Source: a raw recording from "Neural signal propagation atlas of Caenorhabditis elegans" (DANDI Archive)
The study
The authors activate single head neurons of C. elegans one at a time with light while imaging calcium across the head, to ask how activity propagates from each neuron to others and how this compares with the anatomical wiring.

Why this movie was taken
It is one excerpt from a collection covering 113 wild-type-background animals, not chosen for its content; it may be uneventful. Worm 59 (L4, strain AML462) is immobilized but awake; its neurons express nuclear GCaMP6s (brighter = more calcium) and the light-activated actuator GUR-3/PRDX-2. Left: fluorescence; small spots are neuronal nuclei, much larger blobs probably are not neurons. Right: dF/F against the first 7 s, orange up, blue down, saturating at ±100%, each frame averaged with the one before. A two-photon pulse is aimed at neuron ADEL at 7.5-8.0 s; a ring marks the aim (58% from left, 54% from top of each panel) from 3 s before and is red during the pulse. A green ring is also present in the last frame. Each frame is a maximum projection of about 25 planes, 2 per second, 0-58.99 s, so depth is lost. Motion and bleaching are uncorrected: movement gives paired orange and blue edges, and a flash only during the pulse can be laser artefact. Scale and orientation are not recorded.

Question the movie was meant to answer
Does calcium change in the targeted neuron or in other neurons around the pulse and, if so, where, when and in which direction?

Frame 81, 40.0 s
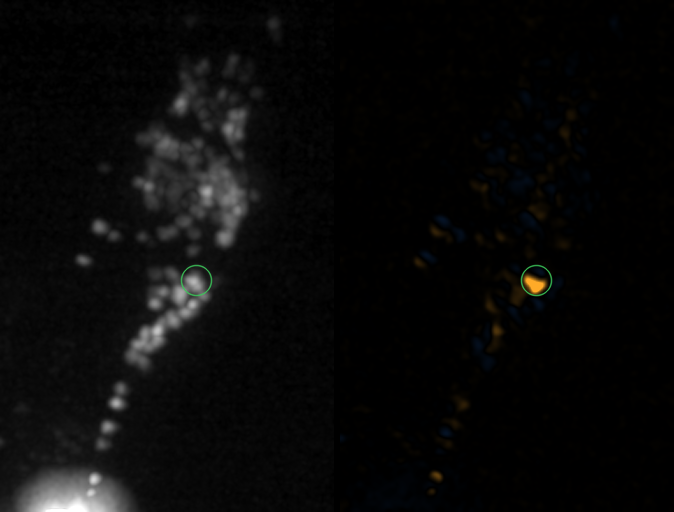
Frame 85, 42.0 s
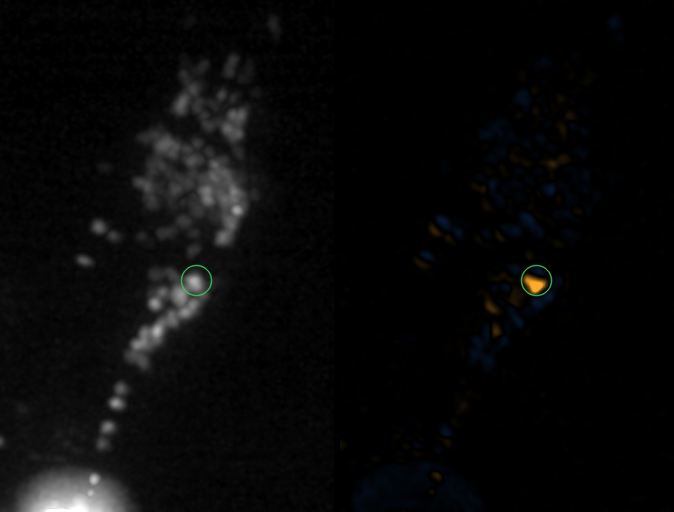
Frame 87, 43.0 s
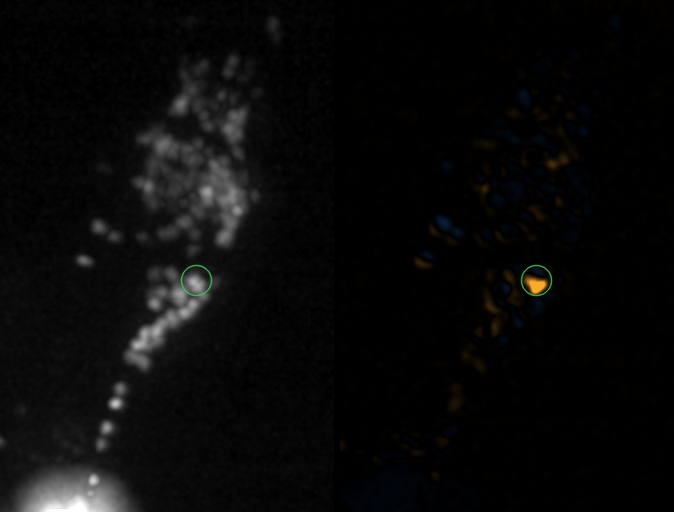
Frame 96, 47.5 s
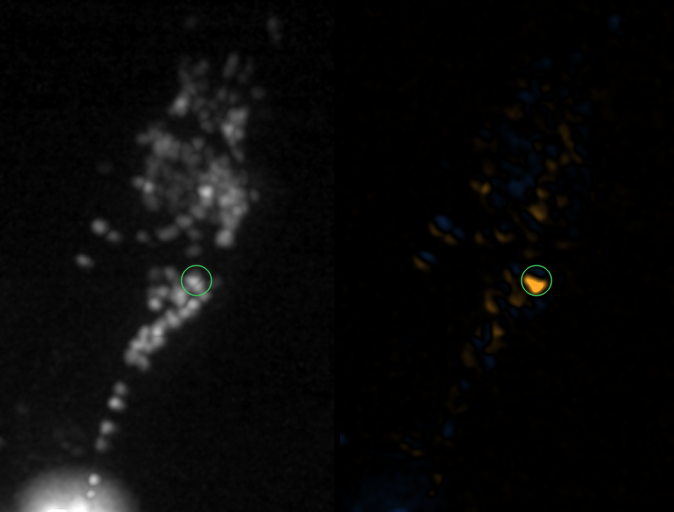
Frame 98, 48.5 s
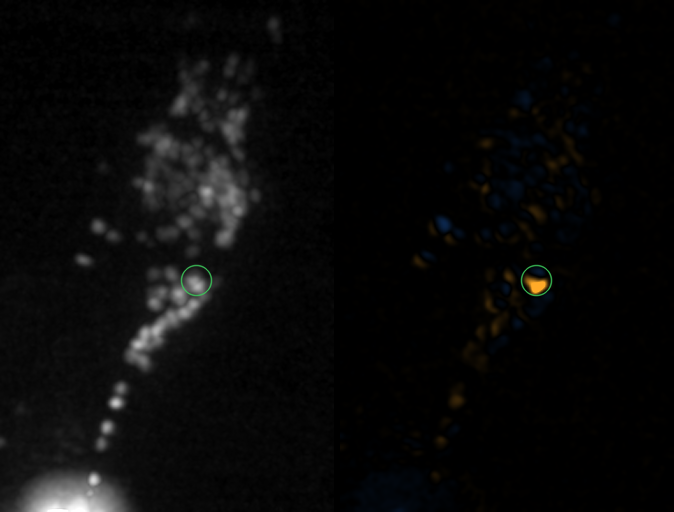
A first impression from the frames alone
A neighbouring neuron ramps slowly to about twice rest, with hints of an onset earlier than noted. Seen: a compact dF/F spot directly anterior to the target is clear from about 53 s and strongest at 58 s, without an equal dim partner, while nearby nuclei hold steady. A weaker spot at the same place is already visible at 37-40 s, again at 47-48.5 s, and faintly at 18.5 s. Inference: this could be a slow ramp or repeated partial episodes rather than an event starting at 45 s. Extrasynaptic dopamine or peptide signalling, a multi-step relay, or spontaneous activity would fit. It is still high at the end.

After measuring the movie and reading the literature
One nucleus brightens late; cause unknown
In one recording, about 36 seconds after one worm neuron was hit with a laser, a single unidentified nucleus about five nucleus-widths away began a steady rise to twice its resting brightness; nothing here shows that the laser caused it.

No sham pulse, repeat ADEL pulse, calcium-insensitive channel, depth or cell identity was available, so cause is untested. What can be claimed is narrow: in one trial, 1 of 59 detected spots away from the target brightened late.

The dopaminergic neuron ADEL was aimed at from 7.5 to 8.0 s. The target flashes, rises slowly to a plateau at about 18-23 s, then declines. A nucleus 70 px away, about 5.5 nuclear widths, later reaches twice its resting brightness and is still climbing when the clip stops. The spot is compact and stationary, without an equal dark partner, robust to ROI size, and no other non-target nucleus passes +38% in late windows. Shared frame flicker hid the onset; once removed, it falls at 43-44 s.

The hints of an earlier onset are weaker. Bumps at 13-22 s and 36-41 s exist, and their mean exceeds that of other nuclei, but they follow sub-pixel head shift better than every surrogate. Held-out fits keep the shape (r about 0.8) but not the level (R2 0.20 and -0.04), so motion is likely, not proven. The early 7-s rise is also ordinary: 11 of 59 spots reach +0.2.

Motion sensitivity cuts both ways: this nucleus is the most shift-correlated of 64, and a maximum projection cannot exclude depth drift or overlap. Against drift, lateral shift after 44 s is no larger than at 13-18 s and predicts only about +0.22. The excerpt ends mid-rise, so peak and duration are unknown.

Other movies do not settle the cause. Slow rises away from the aim occur in 3 of 4 scorable movies (5 nuclei), but most begin within 30 s of a pulse, and the closest lookalike steepens after a second pulse. A matched new onset over 30 s after a pulse occurs in 0 of 4. Before the pulse, 0 of 545 spots rose by half, in only 7 s each; this offers no support for a high spontaneous rate.

The paper averages over 30 s and would not capture this onset. It describes slow spontaneous oscillations, but in another strain and under brighter light. Pulses were given every 30 s, yet none is listed here near 38 s; no convincing flash was found. ADE contacts AVA, RIG and CEPs, so a relay is possible.

I lean to a rise unrelated to ADEL (45%), ahead of a delayed ADEL effect (20%), drift or overlap (17%) and an unlisted pulse (8%). Checking the raw 3D stack and the tagRFP channel should come first, then sham and repeat pulses, before any mutant.

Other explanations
1. Delayed effect of ADEL activation (relay, dopamine or peptide), about 20%. For: the target stays elevated (+1.0 to +1.8 from 13 s). Against: 36 s lag, one trial, ADEL falling when the ramp starts. Not testable here.
2. Depth drift, stack edge or overlap in the projection, about 17%. For: this nucleus is the most shift-correlated of 64 before 42 s, and depth cannot be measured. Against: lateral shift after 44 s is no larger than at 13-18 s, predicted end value only about +0.22, neighbours flat, odd-even sweep difference ordinary (-0.02).
3. An unlisted pulse, or a late effect of one before the clip, about 8%. For: the paper gives pulses every 30 s, three of the other movies list one near 38 s, and onset here is 5-6 s after that time. Against: none recorded; no convincing flash near 38 s outside the bright blob, though an off-neuron flash could be missed.
4. Bleaching, display scaling, shared flicker: excluded as sole cause; the ramp sharpens when flicker is removed.

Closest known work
Nearest: PMC10632145, opened in passages. Same dataset; slow spontaneous oscillations and variable evoked responses are reported. Differs: oscillations there are population-wide, in another strain and under brighter light. Left as new: only one unidentified nucleus ramping alone from 43-44 s in one trial. 
PMC11228852 (TWISP), passages opened: same worm system; little actuator crosstalk at 505 nm; late ramps not treated in those passages. 
PMC12539964, passages opened: ADE outputs include AVA, RIG and CEPs, so a relay is possible; no such response in those passages. 
PMC4872038, passages opened: ADE could not be analysed, dim GCaMP. 
PMC13661047, opened: the searched words occurred only in references. 
PMC6624016, listed only: models motor commands up to 30 s ahead; a lead, not a test.

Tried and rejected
Shared flicker as the source of the ramp: rejected. Sweep-direction alternation: ordinary. 'Co-ramping' nuclei (r up to 0.98) changed only +0.03 to +0.18, so not taken as co-activation. Other2 risers: ring graphics. Other6 'rises' of 57 and 4.3 at (217,89) and (225,92): numerical failure of flicker removal, discarded. Motion regression in other3 and other5 absorbs real slow signal, a caution for the main movie. My first report called other6 a similar late ramp and treated the rises elsewhere as stronger support; a second pulse at 38.1 s and onsets within 30 s of a pulse weaken that, so I lowered the probability.

